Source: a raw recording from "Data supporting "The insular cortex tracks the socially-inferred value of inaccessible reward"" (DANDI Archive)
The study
The authors image the anterior insular cortex of male mice that learned that a cue predicts chocolate milkshake. On separate days the reward is out of reach while three, one or no other mice can get it; innocuous and painful stimuli follow. They ask how the insula represents a reward only others can reach, and whether exclusion changes responses to pain.

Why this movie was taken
It is one of many recordings, not selected for its content and possibly uneventful. This is the touch and pain test after a tone-only control session (cue plays, no mouse can reach the milkshake). Awake wild-type C57BL/6J male Cage19-M1, highest social rank; one-photon miniscope through a GRIN lens. GCaMP7f brightens when neurons are active. Left: fluorescence; right: dF/F of the same field against each pixel's 25th percentile in the clip (black -3.2%, white +37.6%). The clip runs 0 to 59.7 s, 200 frames about 0.3 s apart, each averaging 3 raw frames, from 16.0 min into a 25 min recording. Unspecified logged event at 6.3 s; hot water at 14.8 s; times may be approximate. Fixed contrast; scale not recorded. Stored motion-corrected, 8-bit and apparently spatially filtered: dF/F is only relative, and dark halos may be artefacts. No bleaching correction by the preparers. The mouse's behaviour is not shown.

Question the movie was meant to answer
Does activity in the imaged field change around the hot-water stimulus, and if so where, when and in which direction?

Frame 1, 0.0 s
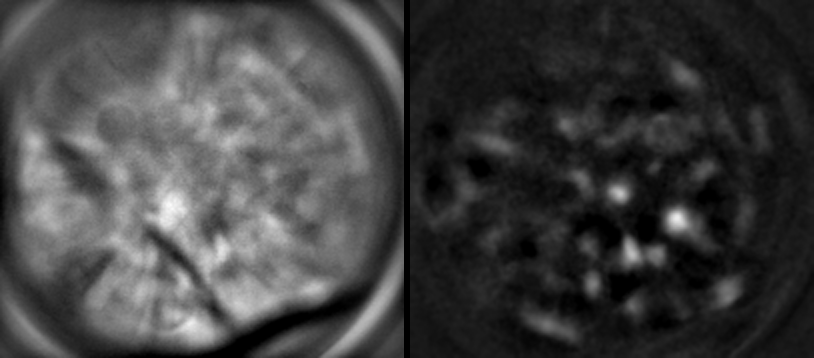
The anterior insular cortex combines signals from the body, including heat, pain and taste, with what the animal expects and values. Its excitatory neurons exchange input with thalamus, amygdala and frontal cortex, while local inhibitory cells keep firing sparse. When a neuron fires, calcium enters through voltage-gated channels and GCaMP7f brightens within a fraction of a second, then dims over roughly a second or more as calcium is cleared, so each glow summarises recent spikes. Blood vessels, probably the dark branching bands in the raw image, cross the tissue because haemoglobin absorbs light. Hot water should excite heat-sensitive nociceptors, whose signals reach insula through spinal cord and thalamus. In mice the main cortical map of skin temperature lies in posterior insula (PMC9946826), so heat may reach these anterior cells partly second-hand; the test is whether they then fire more, fire less or change membership.

Nearly 15 s before the hot water, the network is already active, but sparsely. Two compact, soma-like sources and the leading member of a small cluster close by, about as bright as the dimmer of the two, stand well above their own low baselines, while most of the field is near baseline. This is probably ongoing activity in an awake mouse, perhaps tied to movement, arousal or earlier stimuli, none of which is visible here. The dark surrounds of active cells cannot be read as inhibition, since spatial filtering can create them.

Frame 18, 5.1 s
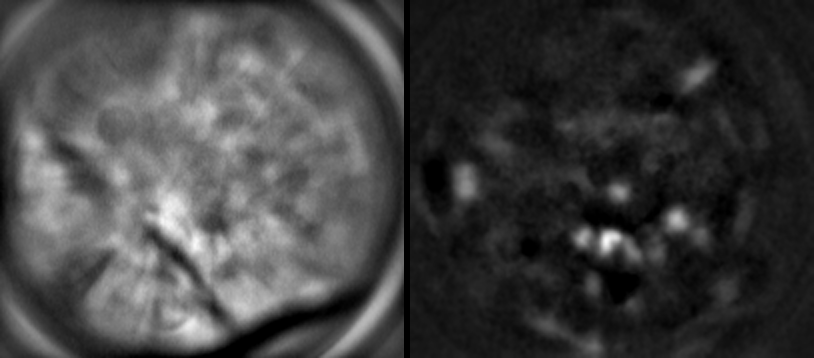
The insular network is changing which cells are active rather than becoming active as a whole, and it does so before the hot water. The two compact neurons bright at the start dim gradually, losing only about a quarter to two fifths of their signal in 5 s. That is slow for GCaMP7f after a single spike, so they are probably still firing at a falling rate, or clearing calcium left by a burst.

Other cells rise in turn. One on the far side jumps between 0.6 and 1.2 s, from about 8% to 20% above baseline, and then fades, as after a short burst. One near the edge of the field rises by about 1.8 s, an elongated source on the opposite side by 2.4 to 3.3 s, and then a tight group beside the thin vessel, which brightens from about 3 s and is strongest now, as the group member bright at the start fades. The steady position of the compact cells argues against tissue movement as the main cause. The staggered onsets suggest separate inputs or local recruitment, rather than one shared drive. The earliest rises precede the 6.3 s event by several seconds; the group's late rise is closer to it, and logged times are approximate.

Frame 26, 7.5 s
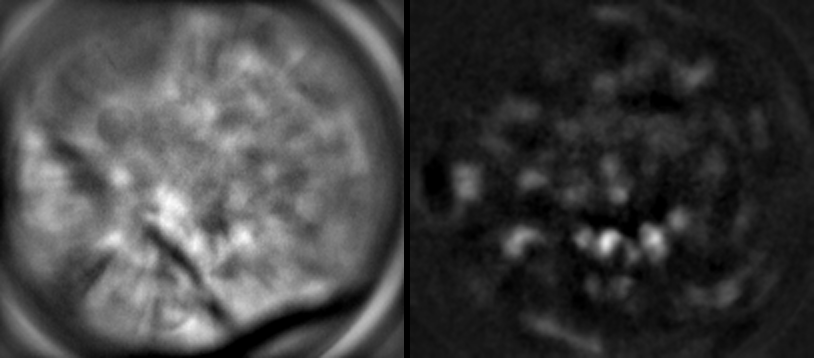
The insula recruits several neurons almost together around the time of the unspecified event, so the active set begins to widen while the earlier cells hold or fade. The group beside the thin vessel keeps its brightness, which probably needs continued firing, and its immediate neighbour, already climbing just before this interval, becomes nearly as bright; the compact neuron next to that one keeps dimming, and these opposite trends in adjacent cells argue against a shared change in focus or blood absorption.

At 6.6 to 7.2 s the central cell, a source at the field's edge and sources along the border of the large vessel leave baseline within about half a second of one another. The source across the thin vessel, faint since about 5.4 s, steepens at the same moment. The share of the field more than 8% above baseline grows from 4.0% at 6.3 s to 5.2% at 7.5 s. Such close onsets in distant cells suggest a common drive, perhaps the event, arousal or movement. The first rises of this wave began 1 to 1.5 s before the logged 6.3 s, so the event can explain all of them only if its logged time is late. Hot water is still about 7 s away.

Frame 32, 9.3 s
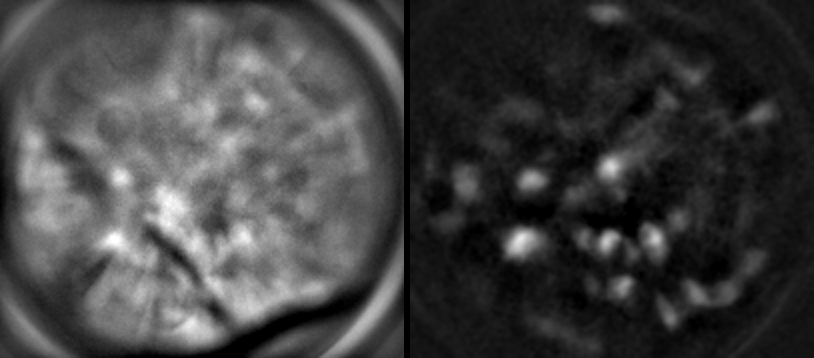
The insula keeps widening its active set, adding later-recruited neurons faster than the earlier group winds down. The share of the field more than 8% above baseline grows from about 5.2% to 7.3% between 7.5 and 9.3 s. The source across the thin vessel keeps climbing to about 8.7 s and is now the strongest in the field, and a smaller soma-like source near it also rises. In the centre, one cell brightens steadily through 9.3 s as the weaker source beside it fades, so these changes are local. A climb lasting 1 to 2 s, longer than GCaMP7f's rise to a brief burst, probably reflects continued firing. The vessel-side group has lost only about a fifth of its signal, so firing there may be falling slowly.

The angular streaks along the border of the large vessel continue a rise that began soon after the event, and the diffuse band extending from the central cell emerges from about 8.4 s. Individual cells keep their positions and the field does not shift, so bulk tissue movement is unlikely; elongated or out-of-focus cells, or a change in vessel diameter, could explain the streaks. With hot water still over 5 s away, this recruitment follows the unspecified event closely enough to make a link plausible, though one occurrence cannot prove it.

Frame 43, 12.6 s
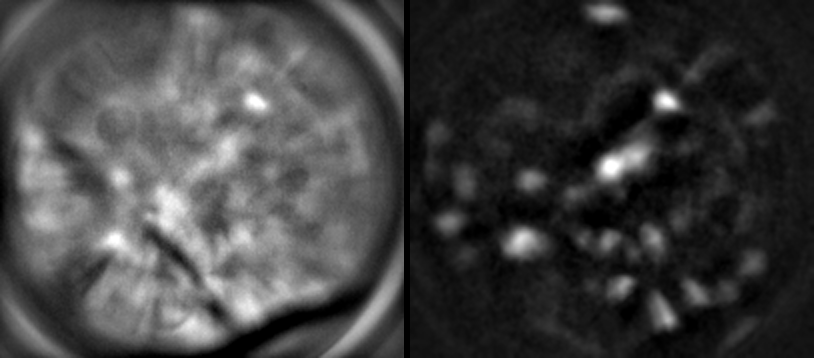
The insula's activity is now concentrating in a central set of neurons while the vessel-side group winds down, still about 2 s before the hot water. The central cell climbs until about 11 s and then holds, overtaking the source across the thin vessel. A second cell farther along ramps steadily from faint to among the brightest in the field, and also brightens in the raw image. A rise lasting about 3 s probably means calcium is building up under repeated or accelerating firing.

The diffuse band beside the central cell condenses into a distinct, adjacent lobe, which favours neuronal activity, though out-of-focus neuropil or a deeper cell could contribute. Near the large vessel, one wedge-shaped source strengthens after 11.4 s as nearby streaks weaken; its origin is less certain. A source at the opposite edge also emerges by 12.0 to 12.6 s. The active area has stopped growing, but its brightest part has expanded, so recruitment has given way to stronger signals in cells already active. These ramps mean that high activity in the central cells after the water could simply be carried over.

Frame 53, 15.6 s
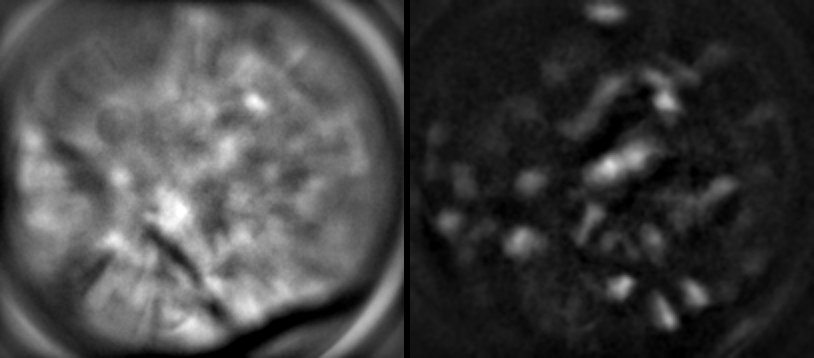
The insula shows no clear network-wide surge in the first 0.8 s after the logged hot water, but one source begins to rise almost at once. At one end of the central chain, a lobe that was steady at about 7% above baseline until 14.7 s climbs from 15.0 s to about 15% by 15.6 s, in raw fluorescence too, partly hidden by its brighter, fading neighbour. Warm-evoked responses in posterior insula start after about 0.3 s in other work (PMC9946826), so the timing would fit heat; chance, or touch and handling, would fit as well, and the logged time is approximate.

The most active cells are winding down. The central pair and the compact cell beyond it dim from about 13.2 s, and the source across the thin vessel was already dimming. This decline began before the water, so it cannot be read as suppression by heat. Two sources near the large vessel stay bright, so the cells are not all falling together.

Other new signals are less clearly neuronal. A long curved band with a dark trough beside it strengthens from 13.2 to 14.4 s, and a streak between the central pair and thin vessel grows from about 13.8 s, both too early for the logged stimulus; a second streak, across the field, starts at about 15.3 s. The field does not shift or lose sharpness, so bulk movement is unlikely; neurites, deeper cells or a vessel change remain possible.

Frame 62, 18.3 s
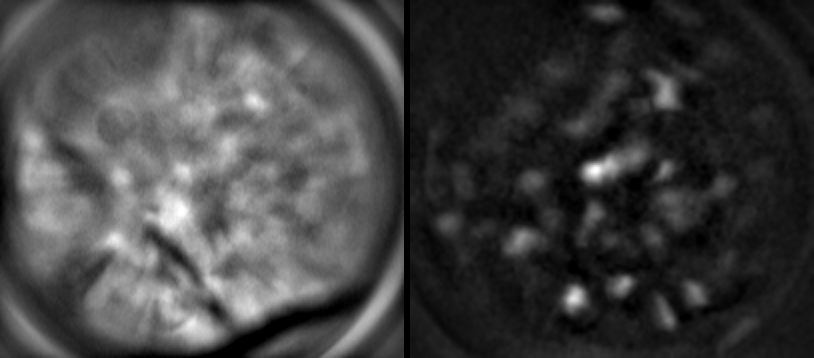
The insula recruits several individual neurons after the logged hot water while others keep winding down, so its response, if this is one, is selective and mixed in direction. A compact neuron between the thin and large vessels, at baseline until 15.3 s, starts to rise at 15.6 to 15.9 s and climbs for about 2.5 s to become one of the strongest sources. This sustained rise probably reflects repeated firing. Starting about 1 s after the water, it is one of two strong candidates for a heat-related cell.

The other is the lobe at one end of the central pair, which keeps the climb it began at 15.0 s, also in raw fluorescence, as the opposite lobe fades. The peak shifts along the chain, suggesting that a third, adjoining cell takes over. Weaker sources join: one beside the fading compact cell flares from about 15.3 to 16.2 s and fades, and a small source beside the chain steps up at 16.2 s and again by 17.7 s, then weakens. The curved band and the streak across the field fade, while a diffuse patch beside that streak persists, perhaps neuropil or deeper cells.

About seven sources begin rising within 2 s of the water, but a similar or larger wave surrounded the unspecified event, so the timing alone does not identify heat.

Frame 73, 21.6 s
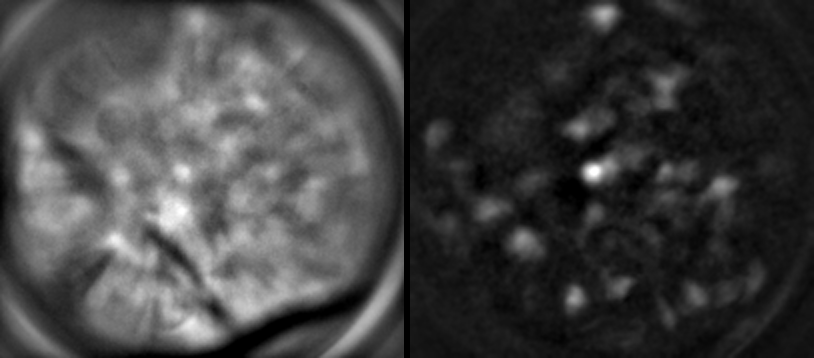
The insula's active set shrinks as one possible heat-responsive cell fades and the other persists. The share of the field more than 8% above baseline falls from 6.4% at 18.3 s to 5.0% at 20 s, so the response candidates do not recruit a wider network. The compact cells on both sides of the thin vessel, including the candidate between the vessels, dim gradually. This fits firing that falls off after a few seconds, but earlier cells rose and fell similarly before the water.

The adjoining lobe that took over at one end of the central chain stays the brightest source while the rest of the chain fades, probably because it keeps firing. Its small neighbour dims until 19.8 s, jumps within about 0.6 s to a peak at 20.7 s, then weakens: a second calcium episode. A source at the field's edge that was active before the water also has a second episode, doubling between 18.6 and 20.1 s. Others join separately: one at another edge from about 19.5 s, one across the thin vessel from about 20.1 s, and one on the opposite side of the field mainly at 21.6 s. These onsets, about 4 to 7 s after the logged water, are late for direct nociceptive drive, so arousal, behaviour or ongoing activity could explain them. Streaks along the large vessel from about 19.2 s may be elongated cells or a vessel change, since the field itself stays still.

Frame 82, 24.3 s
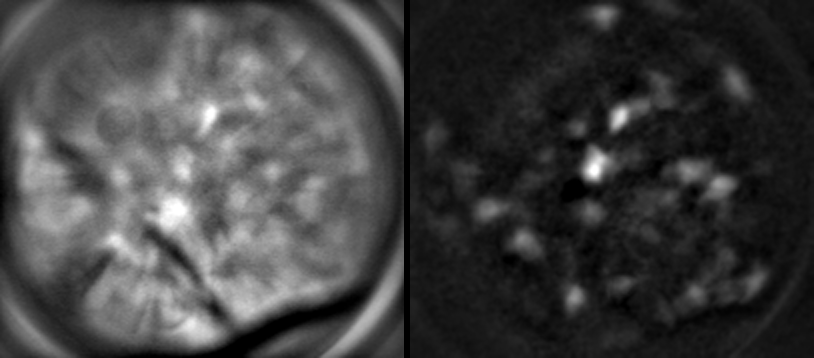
The insula is recruiting another small set of neurons 7 to 9.5 s after the logged hot water, while the two cells that rose soon after the water have levelled off. The compact candidate between the vessels stays near half its peak, and the lobe of the central chain holds close to the display ceiling. The clearest newcomer lies between the central chain and the field's far edge: near baseline until a faint start at about 22.8 s, it climbs through 24.3 s to become one of the strongest sources, and it stands out in raw fluorescence. That steady climb of about 1.5 s suggests repeated firing. Its smaller neighbour fades meanwhile, so a shared focus change is unlikely.

A second lobe grows from the side of the brightest central cell throughout, probably an overlapping cell becoming active. Across the field, a source beside an already active cell rises mainly from 24.0 s. An elongated patch near the edge appears from about 23.1 s, with less certain origin. These staggered late onsets resemble the pre-stimulus turnover and suit ongoing activity, or delayed arousal or behaviour, better than direct heat input. The lobe's plateau, lasting some 5 s, is long for a transient response but could be sustained firing.

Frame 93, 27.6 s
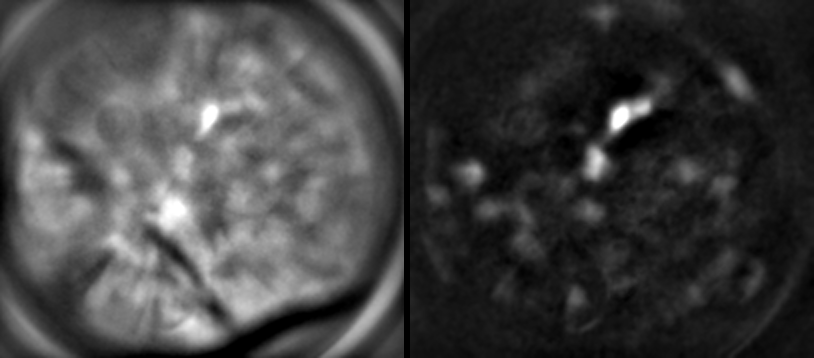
The insula is concentrating its activity in the newest neuron while most other active cells wind down, 9.5 to 12.8 s after the logged hot water. That cell keeps climbing until about 25.8 s, in raw fluorescence too, then stays bright. Rising for some 3 s in total, it probably fires repeatedly and builds up calcium; dF/F reaches the top of the display range, so any later rise there is hidden.

The elongated source touching it dims until 25.8 s, then brightens from 26.4 s. This opposite timing suggests a second cell, though a delayed dendritic signal or slight tissue shift is possible, and the deepening dark trough alongside may be a filtering halo. The older central cell fades and its adjoining lobe becomes as bright, which supports two overlapping cells.

Across the field, two sources rise by 25.5 s as the heat candidate and the far-side pair keep dimming. Such mixed, late changes fit continuing turnover better than a sustained heat response.

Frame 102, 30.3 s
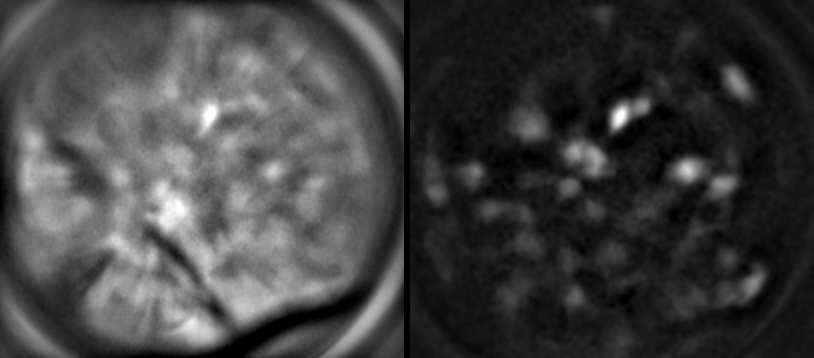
The insula is spreading its activity back across several neurons as the dominant cell passes its peak, about 13 to 15.5 s after the logged hot water. That cell stays at the display ceiling until about 29.4 s and then begins to dim, while the elongated source touching it loses almost half its signal, probably through slowing firing and calcium clearance. The dark trough beside them shrinks as they fade, which supports a filtering halo rather than inhibition.

On the far side of the field, a compact neuron that was weakly active jumps between 28.5 and 29.4 s, from about 12% to 32% above baseline, in raw fluorescence too, then softens slightly. This fast rise suggests a short burst, unlike the slow ramps of earlier cells. Its neighbour toward the edge strengthens by 30.0 s. In the centre, a new lobe joins the older pair from about 28.5 s and a small round source follows by 30.0 s, probably separate cells. A broad, blurred patch nearby grows steadily, perhaps a deeper cell or neuropil.

Such staggered onsets, so late, favour ongoing turnover or behavioural state over direct heat input.

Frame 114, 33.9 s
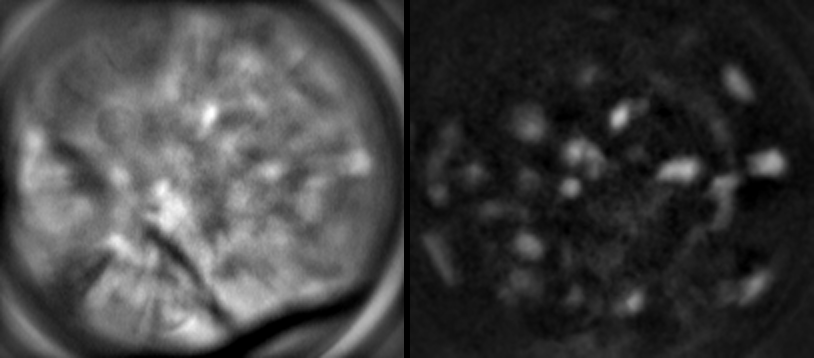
The insula keeps passing activity between neurons 15.5 to 19.1 s after the logged hot water, now adding a cell at the field's far edge. That cell is at baseline until a faint start at 31.5 s, then climbs for about 2 s, in raw fluorescence too, probably through repeated firing. The compact neuron inward of it brightens again until 31.5 s before dimming, so the single short burst I suggested earlier is too simple. As it dims, its signal stretches toward the centre, probably an overlapping cell taking over.

The source between these two gains a thin, curved tail from 30.9 s. This could be a dendrite filling with calcium, but a faint arc continuing past the cell by 33.3 s makes a vessel edge or slight tissue shift equally plausible.

Elsewhere, the formerly dominant cell and the central group fade, while a source near the large vessel emerges by 32.7 s. Such local, opposing changes still fit ongoing turnover better than a heat response.

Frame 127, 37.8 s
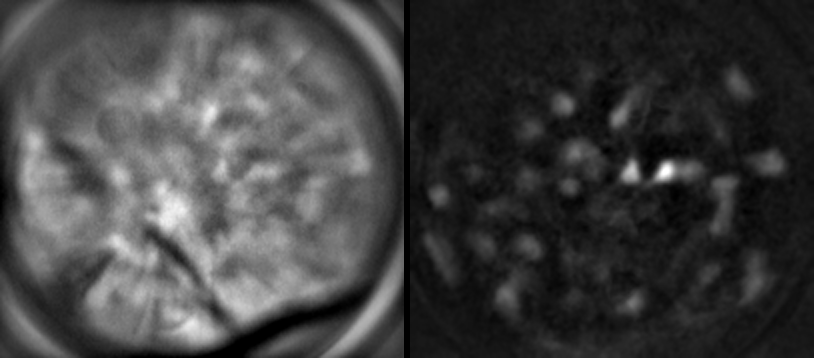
The insula hands activity inward along a row of neighbouring neurons 19.1 to 23 s after the logged hot water, while most other active cells wind down. The signal that was stretching toward the centre now divides: its inner lobe brightens in two steps, from 34.5 to 35.4 s, when it becomes the strongest source, and again from 36.6 to 37.5 s, as the outer lobe fades. Two steps with a partial decline between them suggest two bouts of firing in a separate, overlapping cell. Farther inward, a third source is faint at 35.7 to 36.0 s and climbs through 37.8 s, in raw fluorescence too, probably through repeated firing. Its tapered outline could be a pyramidal soma, but the dark gap beside it may be a filtering halo that sculpts the shape.

A round cell beyond the central group appears by 35.4 s and levels off by about 37 s. The curved tail persists as the faint arc past it weakens, making a vessel edge shared by both less likely. A streak beside the formerly dominant cell emerges at 37.5 to 37.8 s as that cell fades, perhaps another overlapping cell starting up.

The late sequence suggests local recruitment or separate inputs, not a sustained heat response.

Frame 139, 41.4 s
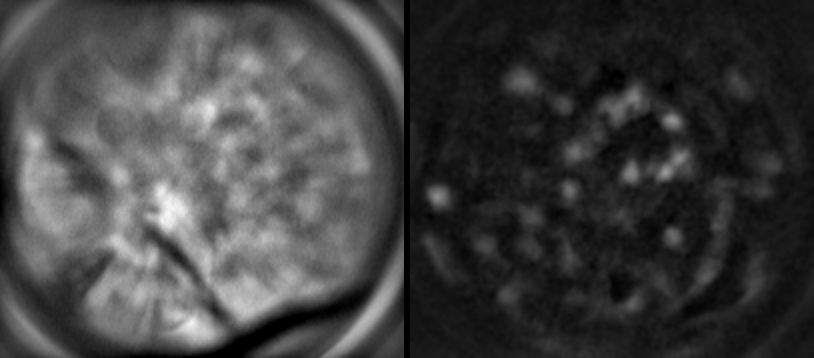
The insula grows quieter as its strong neurons fade and only weaker ones replace them, 23 to 26.6 s after the logged hot water. By 41.4 s almost no part of the field is more than 18% above baseline. The two brightest cells of the row each lose nearly half their signal, probably as firing slows and calcium clears. Meanwhile two compact cells join on opposite sides of the row: one ramps from about 38.1 to 39.3 s, while the other rises mostly between 38.1 and 39.3 s to a slightly higher peak, suggesting a short burst, then slowly fades. A cell at the field's opposite edge strengthens mainly by 40.2 s, and a lobe beside the row's inner cell nearly matches it by 41.4 s.

The streak beside the formerly dominant cell rises until about 39.9 s, outshining that cell, and an irregular cluster then forms beside it; several overlapping cells are the likeliest explanation. Elsewhere, the curved tail keeps its weak, steady signal while the source at its base fades to the same level, which argues against a dendrite simply filling from that cell. By 41.4 s the tail joins a longer band that runs toward the large vessel beside a dark trough; since the field does not shift, a vessel change or a deeper elongated structure is likelier than bulk movement. Staggered, local onsets still favour turnover over delayed heat drive.

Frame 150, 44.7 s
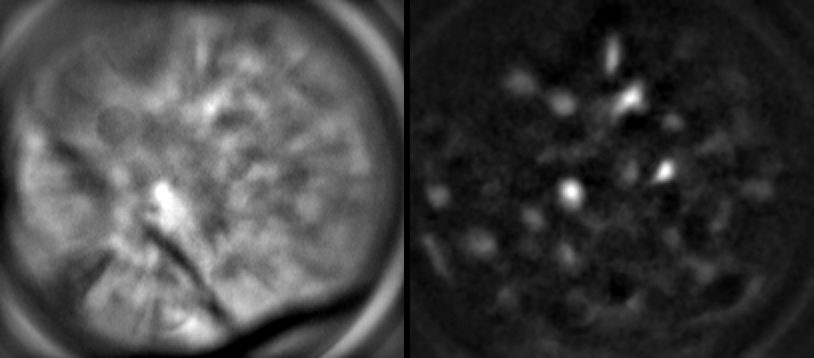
The insula is concentrating its activity again, from many weak sources into three strong ones, 26.6 to 29.9 s after the logged hot water. A round cell near the inner end of the thin vessel climbs first, from 41.4 to about 43 s, in raw fluorescence too, then holds near the display ceiling, probably through continued firing. Across the central field, one of two touching sources jumps between 42.6 and 43.5 s, suggesting a burst, and stays bright while its partner fades. Its tapered end may be a proximal dendrite, or an effect of filtering. Farther out, an irregular cluster fades except for one elongated cell that brightens from about 43.2 s and is among the strongest by 44.7 s, which supports several overlapping cells there.

A narrow streak beyond that cluster grows from 42.6 to 44.4 s and shows in raw fluorescence; a dendrite, an elongated cell or a vessel edge could all explain it. The curved band near the large vessel weakens without any shift of the field, consistent with a passing vessel change or fading deeper activity. Onsets this late and staggered still suit turnover better than heat drive.

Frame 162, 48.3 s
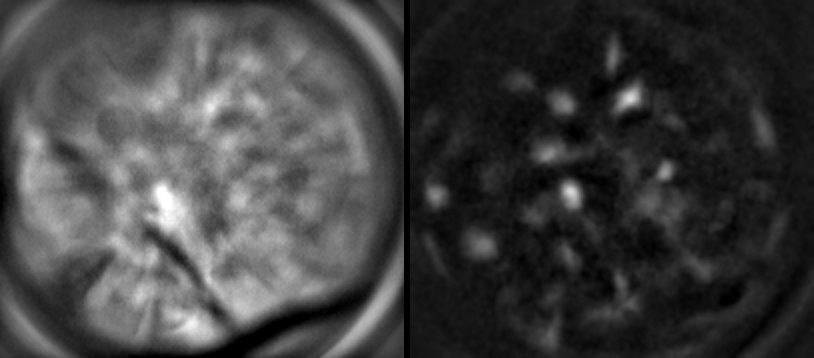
The insula is letting its three strongest neurons wind down at different times and rates while weaker sources take over, 29.9 to 33.5 s after the logged hot water. The tapered cell holds until about 45.9 s and then loses nearly half its brightness in 2.4 s; the elongated cell farther out peaks later, at about 46.5 s, and it and the round cell near the thin vessel dim less. Slowing firing plus calcium clearance probably explains these declines, and the unequal times and rates argue against bleaching or a shared focus change as the main cause.

A source near the large vessel rises until 45.9 s and then fades, a brief episode. Just beyond the round cell, a faint band gives way to a compact source from about 47.1 s, probably a soma becoming active. On the opposite side of the field, one compact cell strengthens modestly.

A diffuse patch beside the tapered cell grows from about 46.5 s, perhaps neuropil or deeper cells. Faint edge streaks also emerge by 48 s, but the field stays in place, so tissue motion is unlikely to have produced the patch. Ongoing turnover remains the better explanation.

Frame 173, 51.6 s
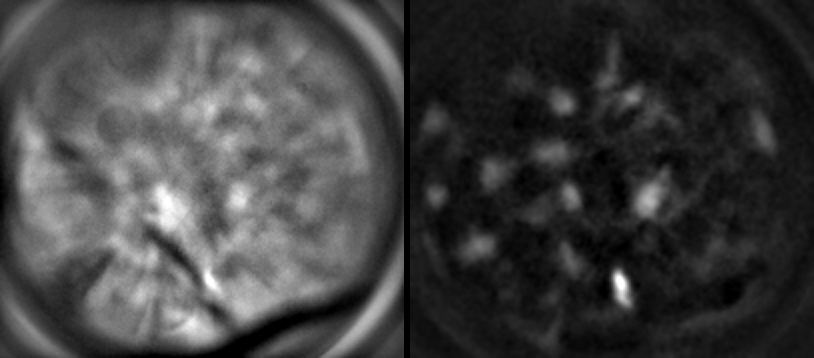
The insula is gathering its activity into two new strong sources as the earlier leaders wind down, 33.5 to 36.8 s after the logged hot water. An elongated source beside the thin vessel, near where it meets the large one, has just left baseline at 48.3 s and climbs to about 51 s, then holds near the display ceiling. It brightens in raw fluorescence too, without a matching band along the rest of the vessel, so a repeatedly firing neuron is likelier than vessel movement; the same site was active for several seconds around the hot water, so this is probably a second episode of one cell.

The diffuse patch beside the tapered cell condenses from 49.5 s into a soma-sized source, also visible in raw fluorescence, as the tapered cell fades. A distinct neuron now explains its core better than neuropil alone, though the faint surround could still be neuropil.

The round cell loses almost half its signal, and the elongated cell farther out fades into a weaker cluster. Modest sources rise on the opposite side of the field. These mixed, local changes again favour turnover over lasting heat drive.

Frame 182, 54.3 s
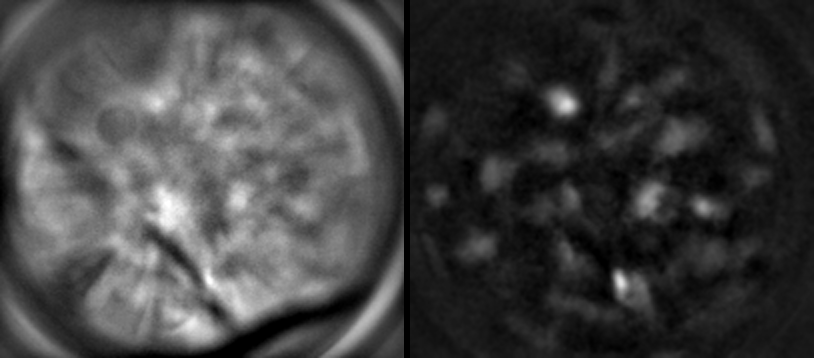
The insula shifts activity to a few other neurons while the two leaders wind down, 36.8 to 39.5 s after the logged hot water. A compact cell on the far side of the field from the large vessel climbs steadily through the interval, doubling its signal by about 54.0 s, in raw fluorescence too, probably through repeated firing; it had two weaker episodes earlier. Beyond the central soma-sized source, another compact cell is barely visible at 52.8 s, clear at 53.4 s and still rising. The central source dims slowly and loses its thin extension, perhaps a dendrite clearing calcium.

The vessel-side source dims as a fainter lobe appears beside it by 53.4 s. Two broad patches farther out emerge at about the same time, one much stronger than the other, just as the dark trough along the large vessel disappears. The field neither shifts nor changes sharpness, so bulk movement is unlikely; a shared input to deeper cells or neuropil, or a change in the vessel, could link them. The compact cells' separate onsets still favour turnover over heat drive.

